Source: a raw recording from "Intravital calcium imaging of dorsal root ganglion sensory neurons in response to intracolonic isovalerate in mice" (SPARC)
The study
The authors image the intact L6 dorsal root ganglion, exposed by laminectomy, in isoflurane-anaesthetised NaV1.8-GCaMP6s mice of both sexes (10-30 weeks old). Isovalerate (200 μM) is delivered through a rectal catheter. A separate group receives alosetron, a 5-HT3 receptor antagonist, 10 minutes before isovalerate. This mouse is in the alosetron plus isovalerate group.

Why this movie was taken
It is one of many recordings made to compare neuronal activity at baseline and after isovalerate, with and without alosetron. Grey is GCaMP6s in NaV1.8 neurons (brighter when calcium rises). Single-panel confocal view, 1.66 µm per pixel, 506 frames from 0 to about 1025 s (about 2 s per frame, although the dataset notes say 1 frame per second). Lightly smoothed, gamma 0.7, one contrast for the whole movie, so brightness cannot be compared between movies. Movement is not corrected. The enema time and the protocol step covered are not recorded. The recording was not chosen for what it shows and may be uneventful.

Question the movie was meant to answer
Does intracolonic isovalerate change the activity of L6 sensory neurons, and does serotonergic signalling through 5-HT3 receptors play a part?

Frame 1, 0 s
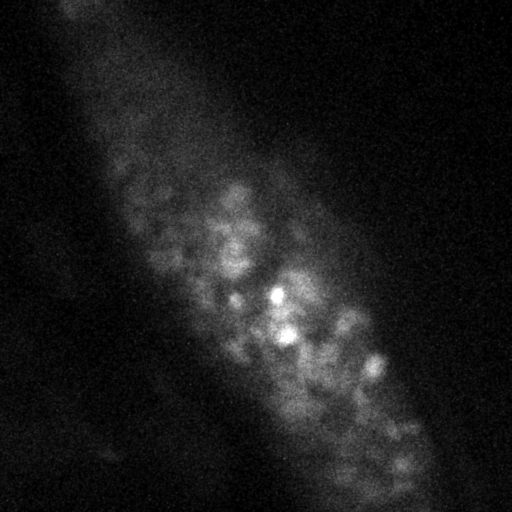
The L6 dorsal root ganglion houses the cell bodies of sensory neurons whose axons reach the colon, other pelvic organs, skin and muscle on one side and the spinal cord on the other. Here GCaMP6s sits in NaV1.8 neurons, mostly nociceptors; when spikes invade a soma, calcium enters through voltage-gated channels and the cell brightens, then dims over seconds as pumps clear it. The experiment asks whether isovalerate in the colon recruits these neurons. In other work, isovalerate excites enterochromaffin cells, whose serotonin acts on 5-HT3 receptors, cation channels on sensory endings; alosetron, given to this mouse, should block that step.

At this moment most of the ganglion appears to be at low calcium: packed somata glow faintly, some as rings around a darker centre, as expected when GCaMP6s is largely kept out of the nucleus. The dim, cell-poor stretch at one end is probably axon bundles or tissue below focus. Two neurons mid-ganglion and one near its edge stand out. They may be firing, or may simply hold more indicator or chronically raised calcium, perhaps from surgical stress; one frame cannot decide. Only a minority of L6 neurons serve the colon, so any response may be sparse.

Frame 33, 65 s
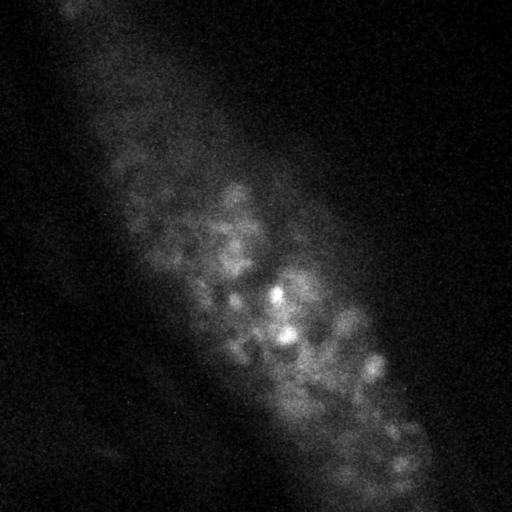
One small neuron near the bright edge cell fires in brief bursts while nearly all of the ganglion rests. Its soma brightens for an instant near 32 s, then nearly doubles at about 40 s and is dim again within some 5 s, as expected when spikes admit calcium and pumps clear it. The edge cell, only a few cell widths away, keeps its level and outline through both rises, so a focus shift is unlikely. A soma toward the cell-rich end also rises briefly near 18 s, and another small cell close to the first is already fading from a rise within the first seconds. These cells rise at different times, with no spread from cell to cell and no group event.

The two mid-ganglion neurons and the edge neuron show no transient. They dim slightly, as does the ganglion as a whole, which fits bleaching or settling of the tissue better than calcium clearance in particular cells. Raised resting calcium, high indicator content or regular firing all remain possible.

This low activity cannot be credited to alosetron, since isovalerate may not yet have been given.

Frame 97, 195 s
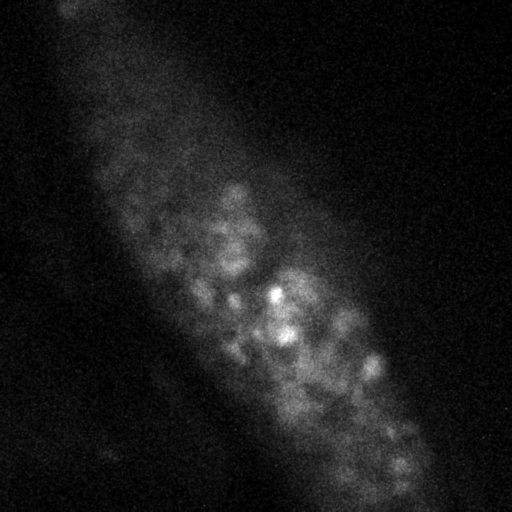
A small set of neurons along one flank of the ganglion fires together, twice within a minute. A soma at the margin, or two touching somata, roughly triples its signal at 148 s, holds it for about 4 s and clears by about 162 s. A second soma farther along that flank and a third deeper toward the cell-poor end join within 2 to 4 s and fade faster. From about 180 to 192 s the marginal soma rises again, and the deeper one rises twice, near 182 and 190 s, the second time with the other flank cell. The marginal soma's moderate brightness at 195 s is the tail of this burst.

The staggered onsets, the plateau and the gradual decline are what spike-driven calcium entry and clearance produce. The small round neuron beside the marginal soma does not change, which argues against tilt of the flank into focus. The repeated pairing suggests a shared input, perhaps one receptive territory, though chance or coupling within the ganglion is not excluded.

A separate soma on the edge cell's side brightens by about half at 192 s. The three persistently bright neurons show no transients. With the enema time unknown, these bursts cannot be assigned to isovalerate or to spontaneous firing.

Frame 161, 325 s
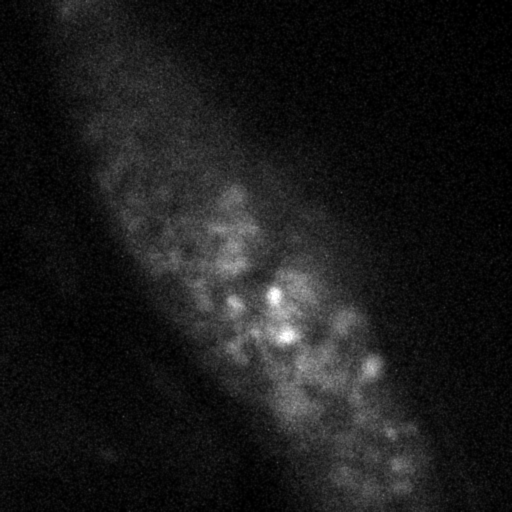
Several neurons in the ganglion fire brief bursts over these two minutes, mostly each on its own schedule. The marginal soma, resting by 217 s, rises again near 245 s and 308 s, each time for only 6 to 8 s. A soma just below the lower mid-ganglion neuron fires near 235, 263 and 308 s, doubling its signal at 308 s together with the marginal soma. The soma on the edge cell's side that rose at 192 s fires again near 243 s.

A small neuron near the edge cell brightens by about 70% at 215 s and fades over several seconds. It lies just beyond the one that fired at 32 and 40 s, so these are neighbouring cells. Near 322 s the small round neuron, or a soma touching it, brightens by about half and is already fading at 325 s. Its broader outline is therefore probably calcium rising in one part of the pair, since neighbouring outlines do not move.

The three persistently bright neurons show no comparable rise, though the mid-ganglion pair is near the display ceiling, so small transients could be hidden. Short bursts in separate cells look like ongoing sporadic activity, but without the enema time they show neither a response to isovalerate nor block by alosetron.

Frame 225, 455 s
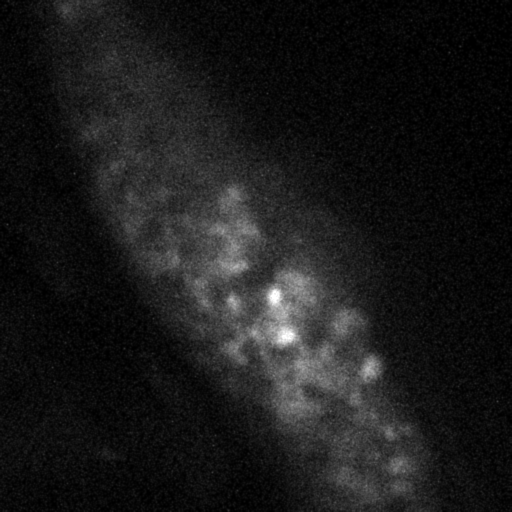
Neurons in the ganglion keep firing sporadically, and one of them holds raised calcium far longer than the others. That soma, at the margin of the flank farther toward the cell-poor end, brightens at about 387 s, partly declines, peaks again near 405 s and is back at rest by about 420 s. Some 30 s above baseline suggests a train or repeated bursts, not a single brief discharge.

The marginal soma and the deeper soma toward the cell-poor end rise together again at 365 s, for about 5 s, so the pairing seen in earlier bursts persists. Single brief rises also occur in a soma toward the cell-rich end near 338 s, in one deeper in that flank near 353 s and in the small neuron near the edge cell near 393 s. The small round neuron is back at its resting level by 347 s and stays near it.

The mid-ganglion pair and the edge neuron show no transients and dim slowly with the rest of the tissue, so irregular bursting in them is unlikely, though regular tonic firing remains possible. Activity is scattered but not absent. With the enema time unknown, it could be baseline or continue despite 5-HT3 block.

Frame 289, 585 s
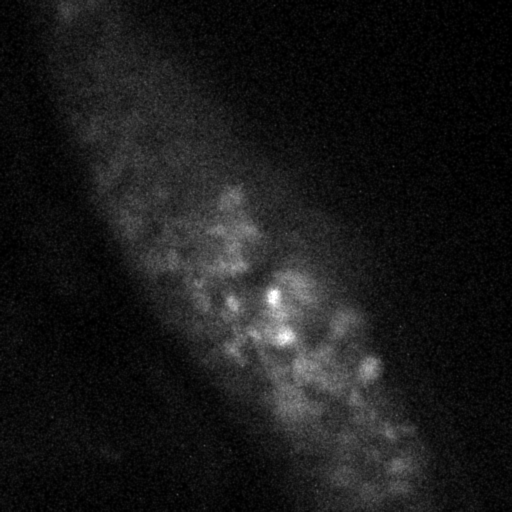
The ganglion passes through its quietest two minutes so far, with a few weak, brief calcium rises and no group event. One or two adjacent somata toward the cell-rich end brighten by about half, for 4 to 6 s each, near 462, 511, 529 and 545 s, which looks like repeated low-rate bursting. A soma on the flank toward the cell-poor end rises briefly at 580 s. The marginal soma, active earlier, stays at rest throughout, so its firing is episodic.

The mid-ganglion pair and the edge neuron still show no transients. Nearly ten minutes without bursts makes high indicator content or chronically raised calcium the likelier explanation for their brightness, though regular tonic firing is not excluded.

The lull follows more active minutes, so activity in this ganglion waxes and wanes by itself or under inputs the record does not report. It cannot be credited to alosetron.

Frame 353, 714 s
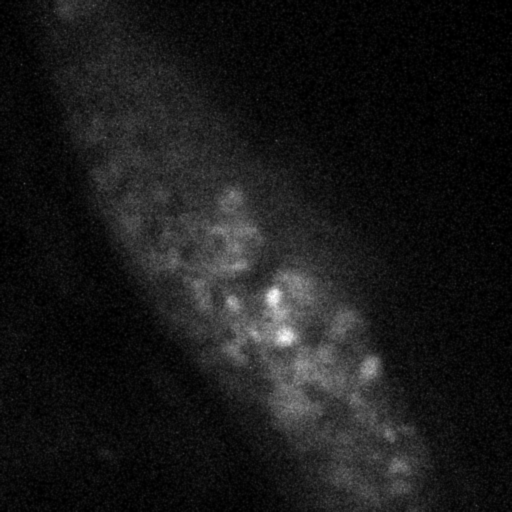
Two neurons on opposite flanks of the ganglion fire within seconds of each other near 690 s. On the marginal soma's flank, a different soma, about 100 µm farther toward the cell-rich end, triples its signal at 690 to 692 s and clears by about 704 s. The marginal soma itself stays at rest. The small neuron near the edge cell doubles at 667 s, fades within about 10 s, and doubles again at 690 s.

The fast rises, slower declines and steady neighbours fit spike-driven calcium entry and clearance, not movement. Because the neuron near the edge cell had already fired alone at 667 s, its overlap with the other cell may be chance, though a shared input is possible.

Other cells fire alone: the small round neuron, or the soma touching it, near 586 s, a flank soma toward the cell-poor end near 590 s, and a soma toward the cell-rich end near 651 and 661 s. The three bright cells show no transients. Similar scattered bursts occurred in the first minutes, so this looks like ongoing sporadic activity, and neither an isovalerate response nor an alosetron effect can be inferred without the enema time.

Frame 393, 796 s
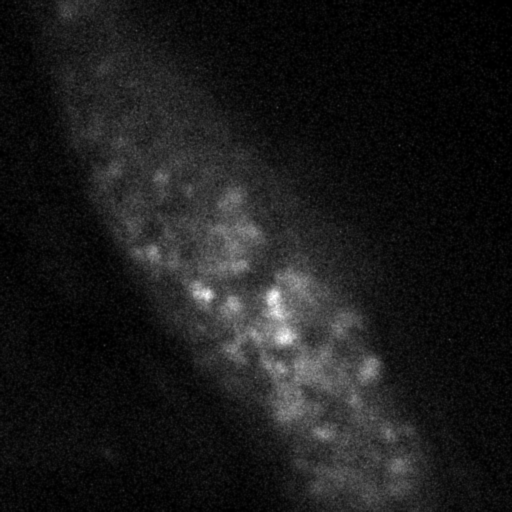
At least eleven neurons spread through the ganglion raise their calcium together at 796 s, after some eighty seconds with only weak single-cell rises. The small round neuron, or the soma touching it, leads at about 790 s. Several others begin to rise at 794 s and the group stands out at 796 s. The marginal soma more than triples its signal. The flank soma and the deeper soma that burst with it near 150 and 190 s join in, as do a soma between the two mid-ganglion neurons, the one below that pair, several toward the cell-rich end and a few faint ones in the cell-poor end.

Synchronous firing is the likelier cause. The tissue shifts by less than about 0.5 µm, the edge cell keeps its level, and the soma that fired strongly at 690 s stays at rest. A brief movement in depth is not wholly excluded from a single moment.

The participants are scattered over about 0.65 mm, with silent cells between them, so a common input such as a colonic contraction, a body movement or touch is a more natural guess than spread from cell to cell. In other work, clustered firing of adjacent neurons appeared after nerve injury but not in sham-operated mice (PMC12140901). Without the enema time, neither isovalerate nor incomplete 5-HT3 block can be inferred.

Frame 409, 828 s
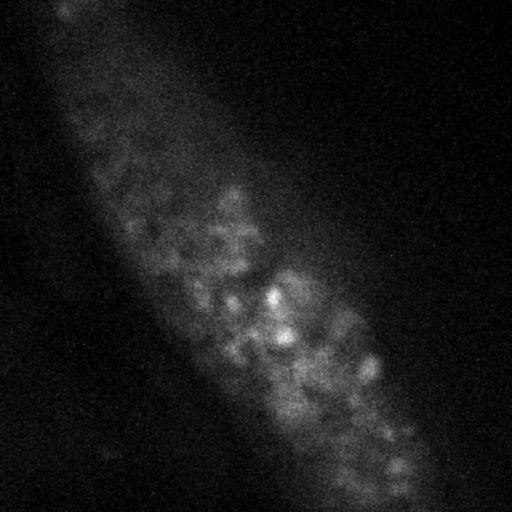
The neurons that fired together at 796 s clear their calcium over the following seconds, each at its own pace. By 802 s the flank soma, the deeper soma toward the cell-poor end and the largest cell-rich-end responder are down to about 15 to 20% of their peak rise and near rest a few seconds later. The marginal soma still holds more than a third of its rise at 802 s and stays above baseline for about 20 s. Graded, unequal decay with cell outlines in place is what GCaMP6s shows after bursts of different strength. A tissue movement would instead release all cells at once.

The marginal soma fires again, doubling its signal at 822 s, and is near rest by 828 s. One small cell toward the cell-rich end rises weakly with it, and another deeper in the ganglion fires alone at 809 s. The rest of the group does not return, so the shared drive was brief while one cell stayed excitable or received further input.

The two mid-ganglion neurons show no transient. This is firing of unknown origin: nothing in the frames ties it to isovalerate, and alosetron's effect cannot be judged from it.

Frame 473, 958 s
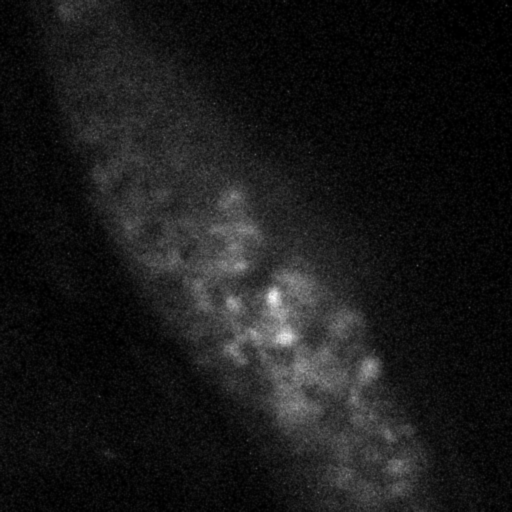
Scattered neurons fire in separate bursts, and three of them coincide near 870 s. Two faint somata in the cell-poor end and one toward the cell-rich end each brighten by about 80 to 100% within 2 s of one another and fade over 6 to 8 s. That end of the ganglion therefore does hold responsive neurons, probably deep or dimly labelled. The distance between the cells suggests a common input, although chance is possible.

The small neuron near the bright edge cell fires alone near 891 s, rising by about 70% and nearly back to rest within about 6 s. This is the neuron that fired near 32, 40, 667 and 690 s. The edge cell and the mid-ganglion pair stay free of transients, so movement does not explain the rise. A flank soma toward the cell-poor end fires near 935 s and the small round neuron, or its contact, near 949 s. The marginal soma stays at rest.

Activity in single cells has recurred since the first minute, so nothing marks these neurons as colonic, isovalerate-driven or 5-HT3-dependent.

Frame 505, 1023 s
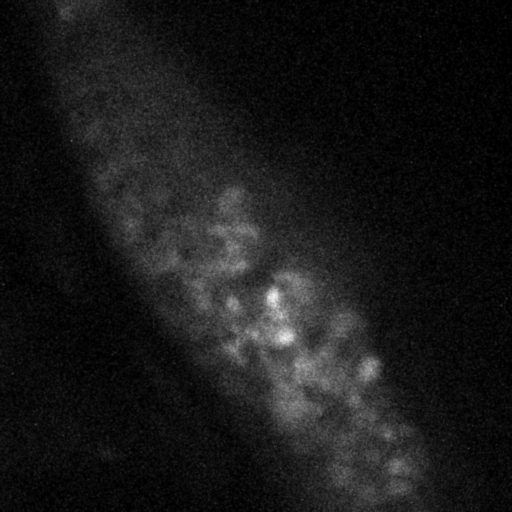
One soma toward the cell-rich end fires the strongest burst of this last minute, while most of the ganglion ends near resting calcium. It nearly triples its signal at 976 to 978 s and declines over about 15 s, a slow clearance that suggests a longer train than its earlier weak rises. No group joins it. The small neuron near the edge cell shows no strong burst and the marginal soma stays at rest.

The mid-ganglion pair and the edge neuron remain the brightest after 17 minutes without a clear transient, though they have dimmed by roughly 20 to 35%, alongside a smaller loss across the ganglion. Bleaching or slow drift probably explains that loss. High indicator content or chronically raised calcium is the likeliest reason for their brightness, with regular tonic firing still possible.

Across the recording, NaV1.8 neurons fire sporadically in individual cells, sometimes in a small recurring set, and once together at 796 s. No lasting change in activity appears. Whether this is baseline firing or activity under isovalerate and 5-HT3 block needs the enema time, this mouse's baseline and the group without alosetron.

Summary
The L6 ganglion holds somata of sensory neurons serving colon, other pelvic organs, skin and muscle. In NaV1.8 neurons, spikes admit calcium, GCaMP6s brightens, and clearance dims it again. Over 17 minutes most neurons stayed near resting calcium while a minority fired brief bursts, usually alone. A soma, or touching pair, at one margin fired near 148, 185, 245, 308, 365, 796 and 822 s, several times with the same deeper cell. A different soma on that flank fired at 690 s. A small neuron near the bright edge cell fired near 32, 40, 667, 690 and 891 s, and a neighbour of it near 215 s. One soma held raised calcium for about 30 s from 387 s. At 796 s at least eleven scattered neurons rose together and decayed over seconds at unequal rates, with almost no tissue shift, so this was probably synchronous firing. Three faint or distant cells coincided near 870 s, and one soma fired strongly at 976 s. Two mid-ganglion neurons and one edge neuron stayed bright without clear transients, dimming slowly. No sustained recruitment was seen.

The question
This movie does not answer the question. Sporadic firing runs from the first minute to the last, with busier and quieter spells but no lasting step, and the group event at 796 s stands alone. None of it has a known relation to the enema. It would fit a baseline recording, firing that 5-HT3 block does not touch, or a small response masked by ongoing activity. No neuron is identified as colonic, and in other work colorectal neurons are under a tenth of L6 neurons (PMC6513768). A review of other recordings of lumbosacral ganglia reports isovalerate responses in only 2.2% of neurons in females, with higher basal activity than in males, and alosetron reducing the response in males (PMC13257258). A response that sparse could not be picked out here. Testing isovalerate needs this mouse's baseline and the enema time; testing serotonin's part needs the group given isovalerate without alosetron.

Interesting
First, at least eleven neurons over about 0.65 mm fire together at 796 s, with silent cells between them. I am fairly sure this is calcium, since decay is graded and unequal, but not of its cause. A contraction, movement or touch reaching many receptive fields is my first guess. Coupling within the ganglion is possible but weaker, since clustered firing of adjacent neurons was found after nerve injury and not in sham-operated mice (PMC12140901). Breathing and colonic pressure recordings, dorsal root and nerve recording, and gap-junction block would separate these.

Second, a small set fires repeatedly together: the marginal soma and a deeper cell toward the cell-poor end near 150, 190, 365 and 796 s, with a flank cell in three of these. They may share a receptive territory. Mapping with colonic distension, perineal brushing and retrograde colon labelling would test this.

Third, single neurons burst irregularly throughout. They could be spontaneously active, perhaps sensitised by surgery, or driven by pelvic inputs. In other work, lidocaine on the nerve silenced spontaneous firing arising at an inflamed site (PMC11017743), and the same test would show here whether spikes arise peripherally. It would also show whether the three persistently bright neurons are tonically active or simply rich in indicator.

